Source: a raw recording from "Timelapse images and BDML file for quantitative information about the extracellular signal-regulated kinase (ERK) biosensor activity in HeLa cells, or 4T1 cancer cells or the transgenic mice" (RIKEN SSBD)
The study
The authors use hyBRET-ERK, a cytoplasmic biosensor whose yellow/cyan emission ratio rises when ERK phosphorylates it, read by fluorescence (FRET) or bioluminescence. 4T1 mouse mammary cancer cells expressing it were injected intravenously into nude mice, and metastases were imaged through the intact body or by microscopy of the exposed lung.

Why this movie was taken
To follow the biosensor in tumour cells during treatment with the MEK inhibitor PD-0325901 (5 mg/kg, intravenous; MEK activates ERK). Two-photon imaging (840 nm, one plane) of a lung metastasis in an anaesthetised, ventilated BALB/c nude mouse. Left: biosensor fluorescence green, collagen second harmonic magenta. Right: FRET/CFP ratio, blue 0.80 (lower ERK activity) through green to red 1.75 (higher), brightness following fluorescence; meaningful only in bright tumour cells. Channel identities are inferred; the archive title says TA mutant, thought a mislabel. Injection time is unrecorded, inferred near frames 7-8 (12-14 min). 40 frames, 0-79.2 min, 2 min apart (3.2 min between 31 and 32). Panels 339 µm wide. The view shifts at frame 8; focus drifts, jumping at 20 and 32. No motion correction.

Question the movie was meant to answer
Does the FRET/CFP ratio in tumour cells change around and after inhibitor injection, and if so when, and how uniformly among cells?

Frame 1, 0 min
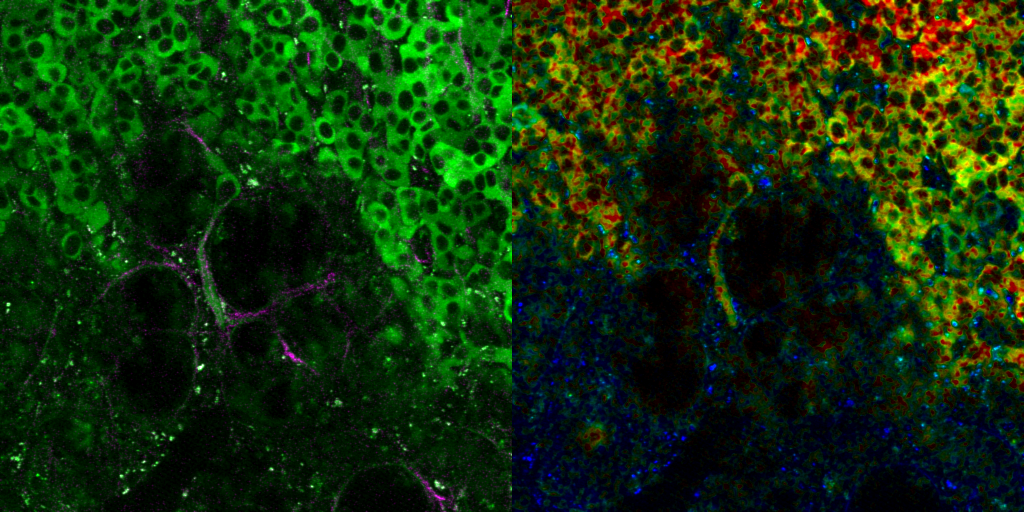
A metastasis of 4T1 mammary cancer cells is growing into living lung, and most of its cells appear to be signalling through ERK before any drug arrives. The tumour cells form a closely packed sheet, each with a bright cytoplasmic ring around a dark nucleus because hyBRET-ERK is kept out of the nucleus. The sheet borders air-filled alveoli, the dark rounded spaces whose thin walls carry collagen. One elongated biosensor-positive cell or cell strand lies along an alveolar wall, ahead of the main mass, perhaps tumour spreading along the septum. Small bright puncta in the parenchyma are probably autofluorescent material or host cells.

In these cells, growth-factor and RAS-RAF signals activate MEK, which phosphorylates ERK. Active ERK phosphorylates the sensor, which folds and raises FRET; phosphatases reverse this. PD-0325901 blocks MEK, so the ratio should fall as existing phosphorylation is removed.

At this baseline the FRET/CFP ratio is intermediate to high across the mass, but uneven: the deeper tumour contains many of the highest values, while a few cells, including some near the margin, read clearly lower. The elongated cell also reads fairly high. Low values in the dim surrounding lung say nothing about ERK there. Without calibration, only the later change can show how much of this ratio depends on MEK.

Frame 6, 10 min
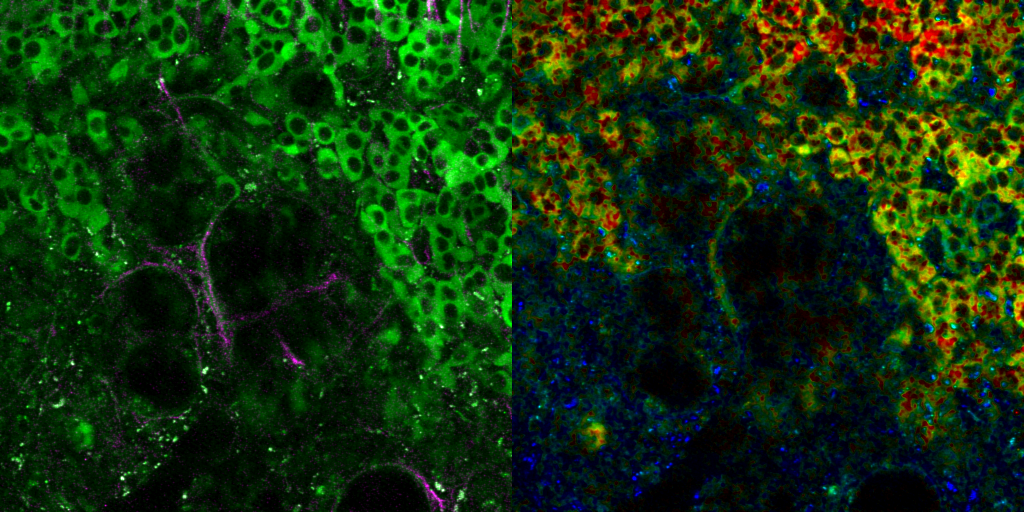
The tumour cells hold their ERK activity steady over these ten minutes, as expected if PD-0325901 has not yet arrived. The ratio stays intermediate to high across the mass, with the deeper tumour still highest. A small group of low-reading cells near the right-hand margin stays low throughout, so at least part of the cell-to-cell difference persists for minutes and is not just pixel noise. Probably MEK and the opposing phosphatases are balanced at a different set point in each cell, though this plane cannot say why.

The elongated cell along the alveolar wall reads somewhat lower than at the start, but its ratio wavers between frames and it is thin and dim, so I would not call this a loss of signalling.

The dim band crossing the upper tumour at 10 min is not cell loss: it appears within one frame while cells on both sides remain. Lung movement during the scan probably brought another depth into view there.

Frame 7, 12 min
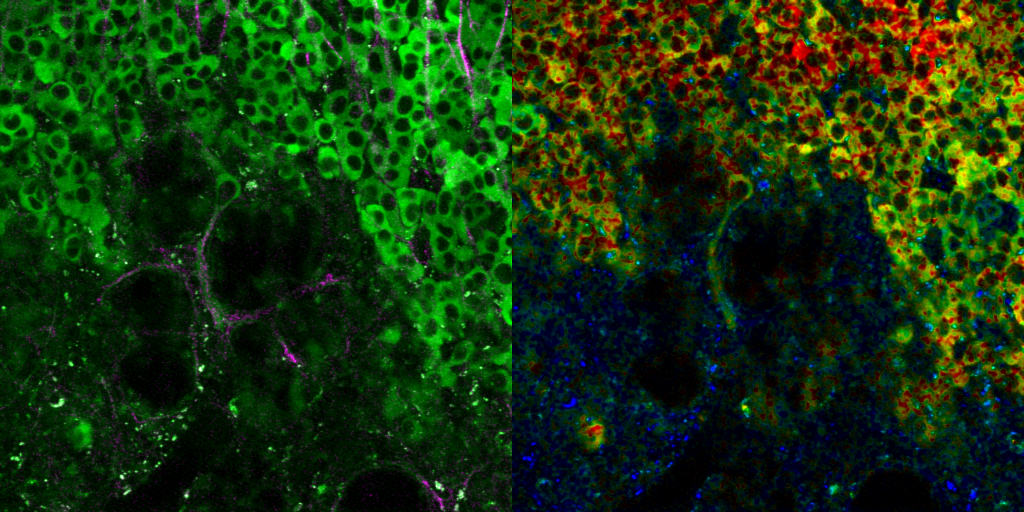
The tumour cells are still signalling through ERK at their earlier level, with no sign yet of MEK inhibition. The ratio remains intermediate to high across the mass and highest in the deep tumour, while the low-reading group near the right-hand margin stays low. If PD-0325901 was injected around now, this is the last baseline or the first moments of exposure. The drug would still have to reach the cells and block MEK, and phosphatases would then have to strip phosphate from ERK and from the sensor before the ratio could fall.

Tumour cells again fill the band that was dim at 10 min, which supports lung movement rather than cell loss. Collagen strands show more clearly between the upper tumour cells. Either matrix runs among these cells, as old alveolar walls or new stroma, or the plane has edged toward a separate collagen layer such as the pleura; one plane cannot decide. The elongated cell along the alveolar wall keeps its shape and its intermediate ratio, so its earlier dip has not progressed.

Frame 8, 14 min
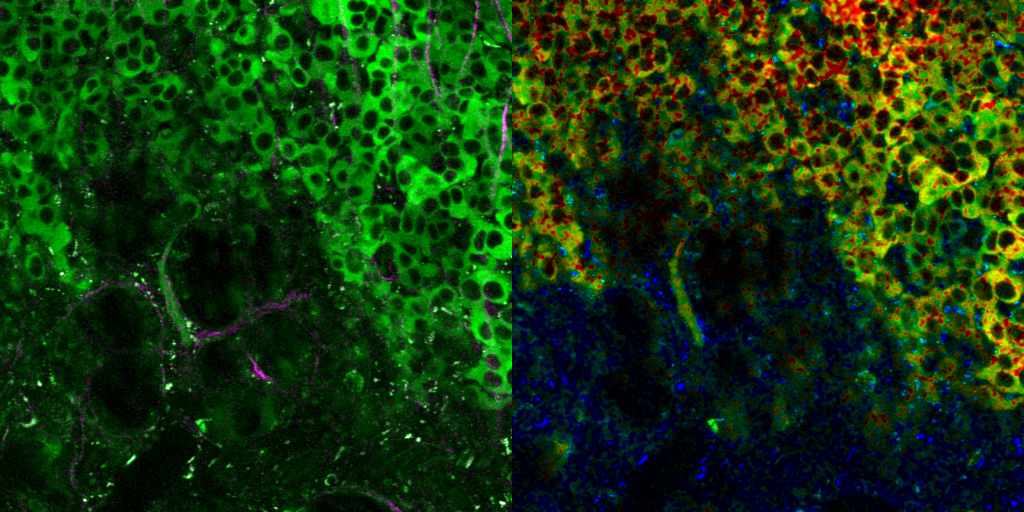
The tumour cells show what is probably the first step of losing ERK activity: the ratio dips slightly but almost everywhere. Margins and interior each read about 0.03-0.05 lower than their baseline, against a baseline wobble of only 0.01-0.03, and the highest values thin out most visibly. One frame is not proof, because the tissue moved in this interval and a slightly different depth could contribute. If the drug has just entered the blood, inhibition should show as a decline that continues across many cells.

The tissue and its collagen strands move together relative to the view, so the shift is displacement of the lung or stage, possibly from handling at injection, and not cell migration. It also brings new cells in at the right-hand edge, so the fields cannot be compared position by position. Cells I can match keep their rank: the bright cluster near the right-hand margin stays intermediate, the neighbouring low group stays low, and the deepest tumour stays highest.

The elongated cell still lies against its alveolar wall with an intermediate ratio. Its rounded end has dimmed, probably by leaving the focal plane.

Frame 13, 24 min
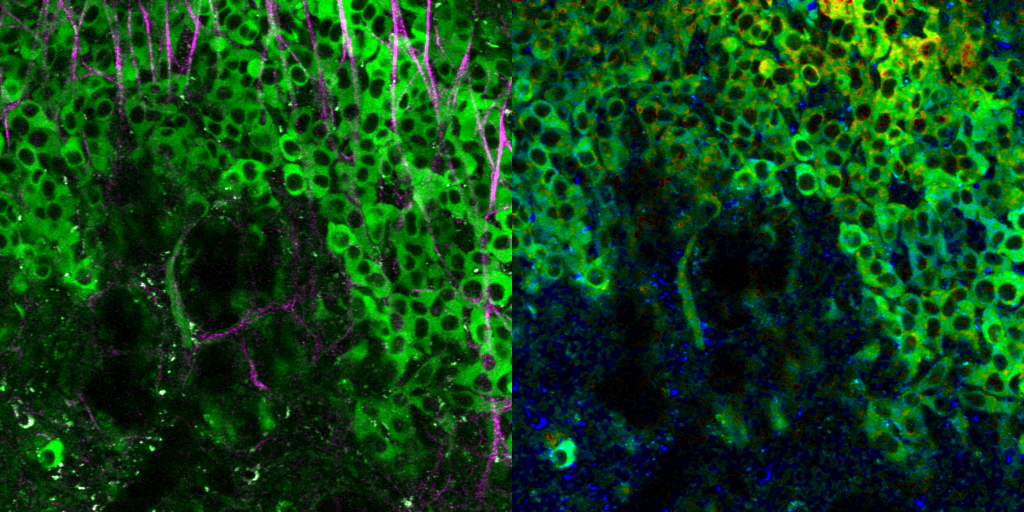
The tumour cells are now losing ERK activity together, the response expected once PD-0325901 blocks MEK. The median FRET/CFP ratio, about 1.50 at baseline, is already 1.42 at 16 min, 1.36 at 18 min and 1.25 at 24 min, when most cells read intermediate to low-intermediate. With MEK blocked, phosphatases probably strip phosphate from ERK and then from hyBRET-ERK, so the sensor's decline should lag behind ERK itself.

Focus drift brings more collagen into view, but depth alone is an unlikely cause: a solitary cell out in the parenchyma, in focus from 16 min, falls step by step from about 1.34 to 1.14. Tumour cells keep their shape and bright biosensor, so they are losing signalling, not visibly dying.

Margin and interior fall at much the same pace, each losing roughly 0.2-0.3. The upper-right interior still holds the highest values mainly because it started highest, so these frames give no sign that drug reaches the edge first. The low group near the right-hand margin also falls, from about 1.33 to 1.13, so even those cells carried MEK-dependent signal. The elongated cell changes little beyond its usual wavering.

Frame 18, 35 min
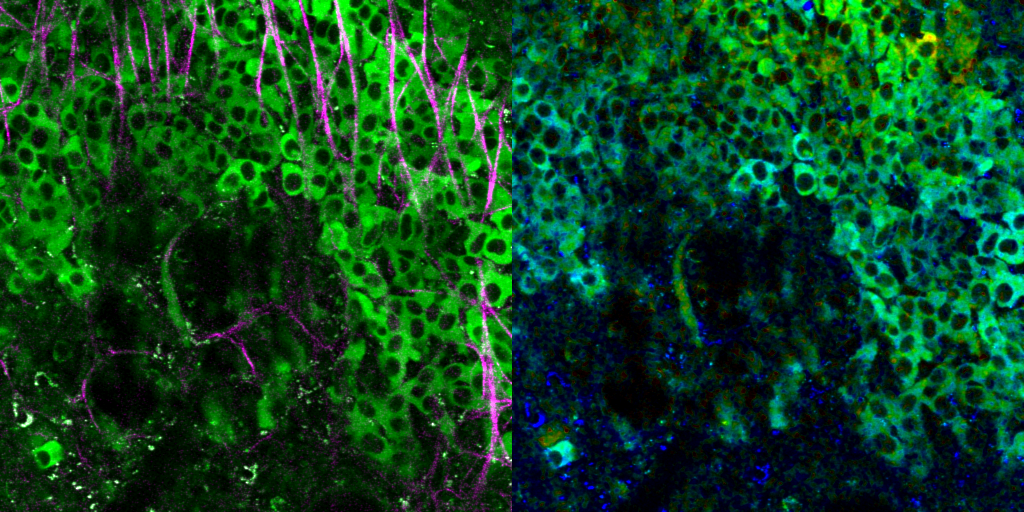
The tumour cells are sinking deeper into MEK inhibition, margin and interior together and ever more slowly. The median ratio falls from 1.25 to 1.15, with steps of nearly 0.03 per frame at first and about half that by 35 min. A decline that slows smoothly is what phosphatases would give when they work through a shrinking pool of phosphorylated hyBRET-ERK that MEK and ERK no longer refill. Margin cells lose about 0.1, as do interior cells, and neither has yet stopped falling.

The upper-right interior, highest at 24 min, falls mainly to intermediate values, leaving a small patch and one conspicuously high cell. Because it loses about as much as the rest, most of these cells are starting from a higher level rather than being delayed or unresponsive.

The solitary parenchymal cell was already low and falls only a little more. The shaft of the elongated structure hardly declines while tumour cells around it do. Autofluorescence could hold its ratio steady, so its identity as tumour remains uncertain. Matched tumour cells keep their outlines and biosensor, with no visible sign of death.

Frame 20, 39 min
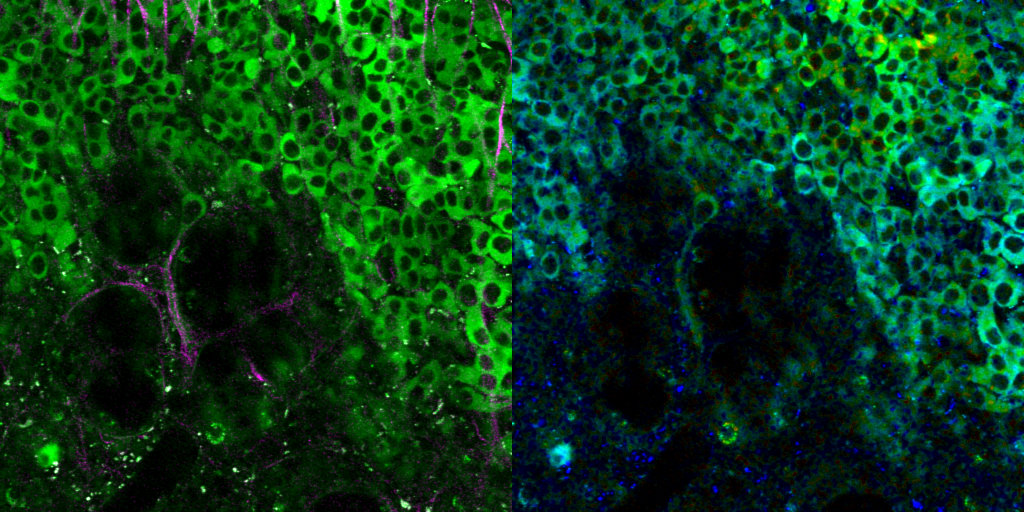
The tumour cells remain under MEK inhibition, with ERK activity still ebbing but slowly. The median ratio slips from 1.15 to 1.13 between 35 and 39 min, at margin and interior alike. At 39 min the focus jumps, so many cells are newly sampled, yet these too read mostly low to intermediate and continue the same slow decline, showing that the suppression is not confined to one layer. The upper-right interior still holds the highest ratios, including a few high cells, but I cannot say whether they are the same ones. The solitary parenchymal cell stays low.

The long collagen strands largely vanish with the jump, so they occupy one depth layer, perhaps pleural matrix, rather than running through the whole metastasis.

The elongated structure regains its rounded end, now with a dark nucleus inside a cytoplasmic ring, which strengthens its identity as a biosensor-positive cell over autofluorescence. Its lower ratio could be a delayed response or simply the new depth.

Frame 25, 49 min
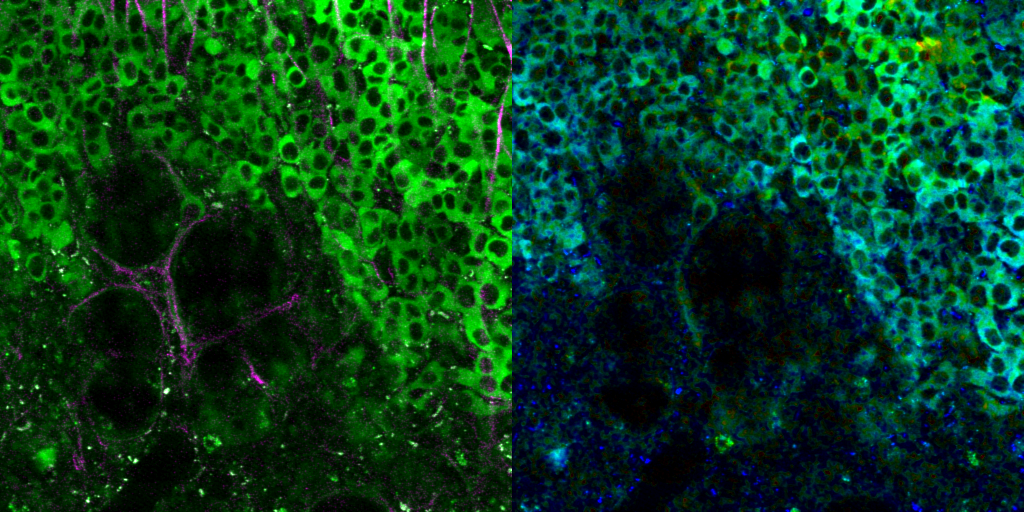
The tumour cells stay under MEK inhibition, and the metastasis is still edging toward lower ERK activity. The median ratio drifts only from 1.13 to 1.10 between 39 and 49 min, and margin and interior each lose about 0.03-0.04, so the tail of the decline is shared rather than confined to one zone. The slope is far gentler than before 35 min, and slow focus drift could account for part of it. I see no rebound, so enough drug probably remains to hold MEK down.

The upper-right interior keeps its small high-ratio patch throughout. Stronger upstream drive, poorer drug access or local background could each sustain it.

The elongated cell now reads about 1.05-1.1, as low as the tumour around it. At baseline, with the same collagen-lined wall in view, its shaft read mostly 1.2-1.3 and its body about 1.3. It has therefore probably responded to MEK inhibition too, though by less than most tumour cells, which favours biosensor over plain autofluorescence. A second process beyond its nucleus becomes clearer along the alveolar wall, probably by entering focus. The shape could still suit a septal host cell, but a drug-responsive signal fits tumour better.

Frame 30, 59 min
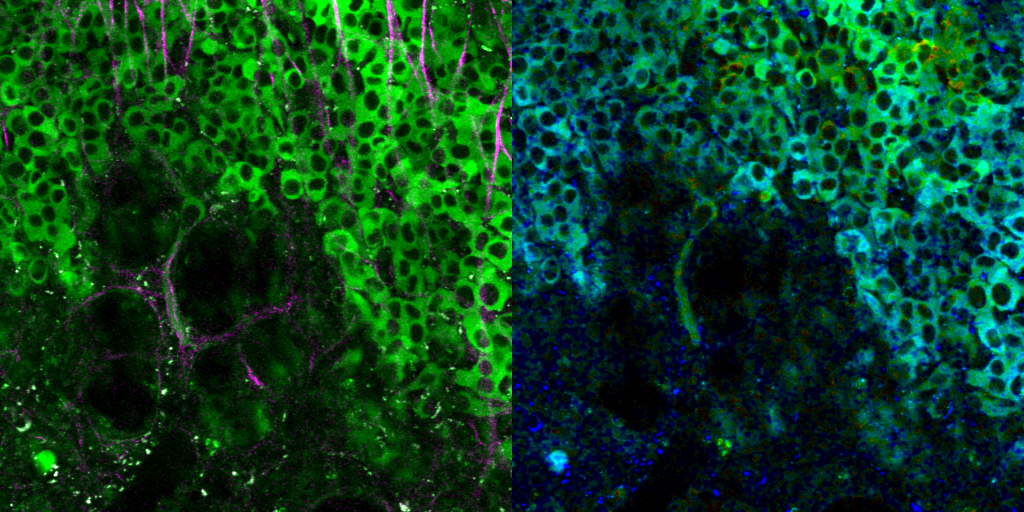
The tumour cells stay under MEK inhibition, and the metastasis has now all but settled into a plateau. Matched margin cells and the solitary parenchymal cell keep low ratios from 49 to 59 min, and the median slips by only about 0.02, close to frame-to-frame variation. MEK-dependent phosphorylation of hyBRET-ERK is therefore probably near its new balance with phosphatases. There is no broad rebound about 45 min after the inferred injection, so effective drug probably remains in the tissue.

The upper-right interior keeps its high-ratio patch, and a few more high-ratio rims are visible there and in the upper centre from 55 to 59 min. The collagen strands also return, so the focal plane is drifting toward their layer; these rims may be newly sampled cells or local background rather than ERK reactivation.

The elongated cell's shaft creeps up from about 1.05 to 1.15 while it brightens and its second process fades. That pairing is better explained by the plane moving through the cell than by recovering ERK, since its cell body does not rise. Tumour cells keep their outlines and show no visible sign of death.

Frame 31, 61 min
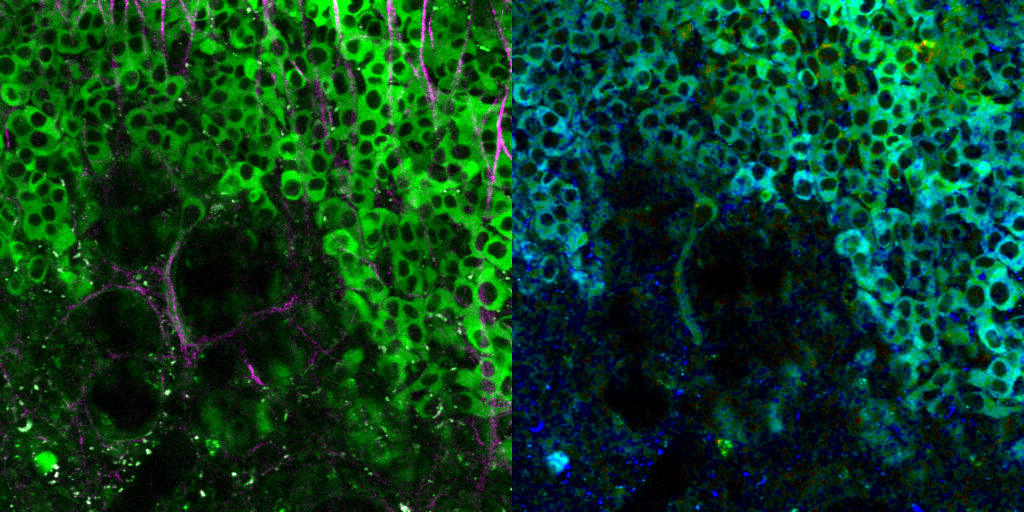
The tumour cells remain on their low-ERK plateau, with MEK apparently still inhibited. Along the lower-right margin, matched cells keep their low to low-intermediate ratios and their differences from neighbours, and the solitary parenchymal cell stays low. Small changes in cell outlines there, with alveolar-wall collagen becoming clearer, fit a slight focus shift better than cell movement.

The high-ratio rims in the upper centre change little in this one interval, and the upper-right patch shrinks somewhat while the surrounding cells remain. The rims are thin, dim and vary from frame to frame, so changing depth, local background or noise could produce the variation. They neither spread nor rise as a group, which gives no support to ERK reactivation, and the patch that remains keeps a few less-inhibited cells possible.

The elongated cell also reads lower, but its ratio has wavered before, so one frame does not establish delayed inhibition.

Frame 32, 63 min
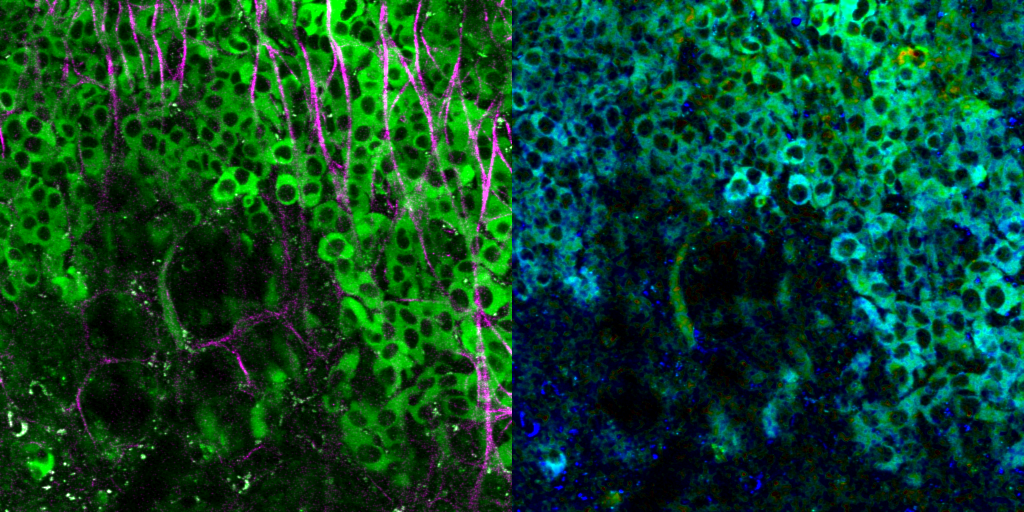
The tumour cells remain on their low-ERK plateau, now sampled in a different layer. Long collagen strands reappear in full within this one interval, far too fast for matrix deposition, so the focus has jumped back toward their layer. Cells recognisable across the jump, including the bright group along the inner margin and the large cells by the right-hand collagen strand, still read low. Cells newly in focus at the lower margin also read low to low-intermediate, so MEK inhibition still appears to reach across depths. The solitary parenchymal cell is cut at another level but stays low.

The upper-right interior does not rise as a whole, although one cell there now shows a distinct high-ratio rim. Because it appears with the plane change, I would not call it ERK recovery; local background or a single less-inhibited cell could explain it.

The elongated cell's shaft rises by about 0.1 as its rounded end leaves focus and the wall collagen overlying the shaft disappears. A step that coincides with the new plane says little about its ERK activity.

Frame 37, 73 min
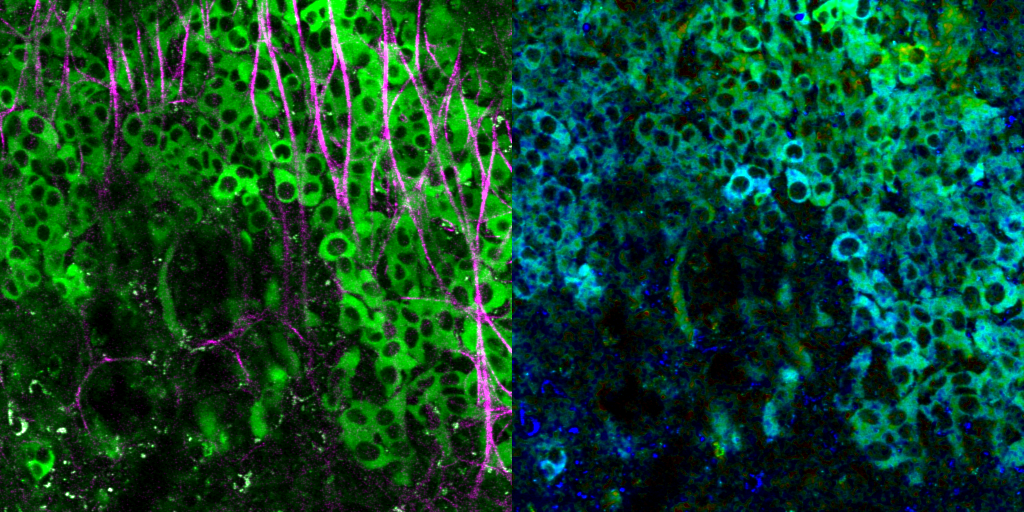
The tumour cells hold their low-ERK plateau for another ten minutes, about an hour after the inferred injection. Because the focal plane drifts only slowly here, many cells can be followed directly: the bright inner-margin group, the large ring-shaped cell below it and the solitary parenchymal cell all stay low from frame to frame, with no coordinated rise. Enough PD-0325901 therefore probably remains to hold MEK down while phosphatases keep hyBRET-ERK largely dephosphorylated. Large cells entering focus at the left-hand side of the tumour also read low.

The upper-right interior still carries its higher values, but the high-ratio rim seen at 63 min softens while a diffuse, cell-poor patch beside it becomes clearer. A signal that does not follow cell outlines suggests local background contributes, though a few less-inhibited cells remain possible.

The elongated cell's shaft dips to intermediate, then rises slightly by 73 min, within its earlier wavering. Matched tumour cells keep their shape and biosensor, with no visible sign of death.

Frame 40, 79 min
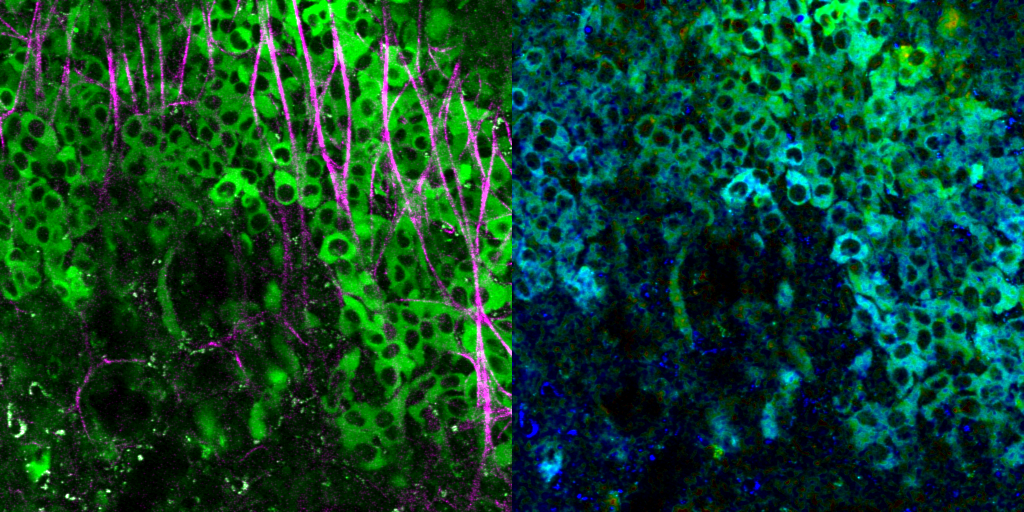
The tumour cells end the recording still on their low-ERK plateau, about 65 min after the inferred injection, with no coordinated recovery. The inner-margin group and the large ring-shaped cell below it keep their low ratios and outlines from 73 to 79 min. The solitary parenchymal cell also stays low, although its nucleus becomes less distinct, probably because the plane cuts it differently. Effective MEK inhibition therefore probably persists, with phosphatases still dominating.

The upper-right interior keeps a few higher-ratio cells, so some heterogeneity remains. The highest diffuse signal nearby lies over dim, blurred fluorescence without cell outlines and says little about ERK. The elongated cell's shaft stays within its usual wavering.

Overall, the metastasis lost ERK activity from about 13-14 min, with half the fall complete by about 22 min at margin and interior alike; the interior ends higher because it began higher. If "TA" means a non-phosphorylatable sensor, that widespread fall supports a mislabelled title. Without a vehicle control, the movie alone cannot prove the drug caused it.

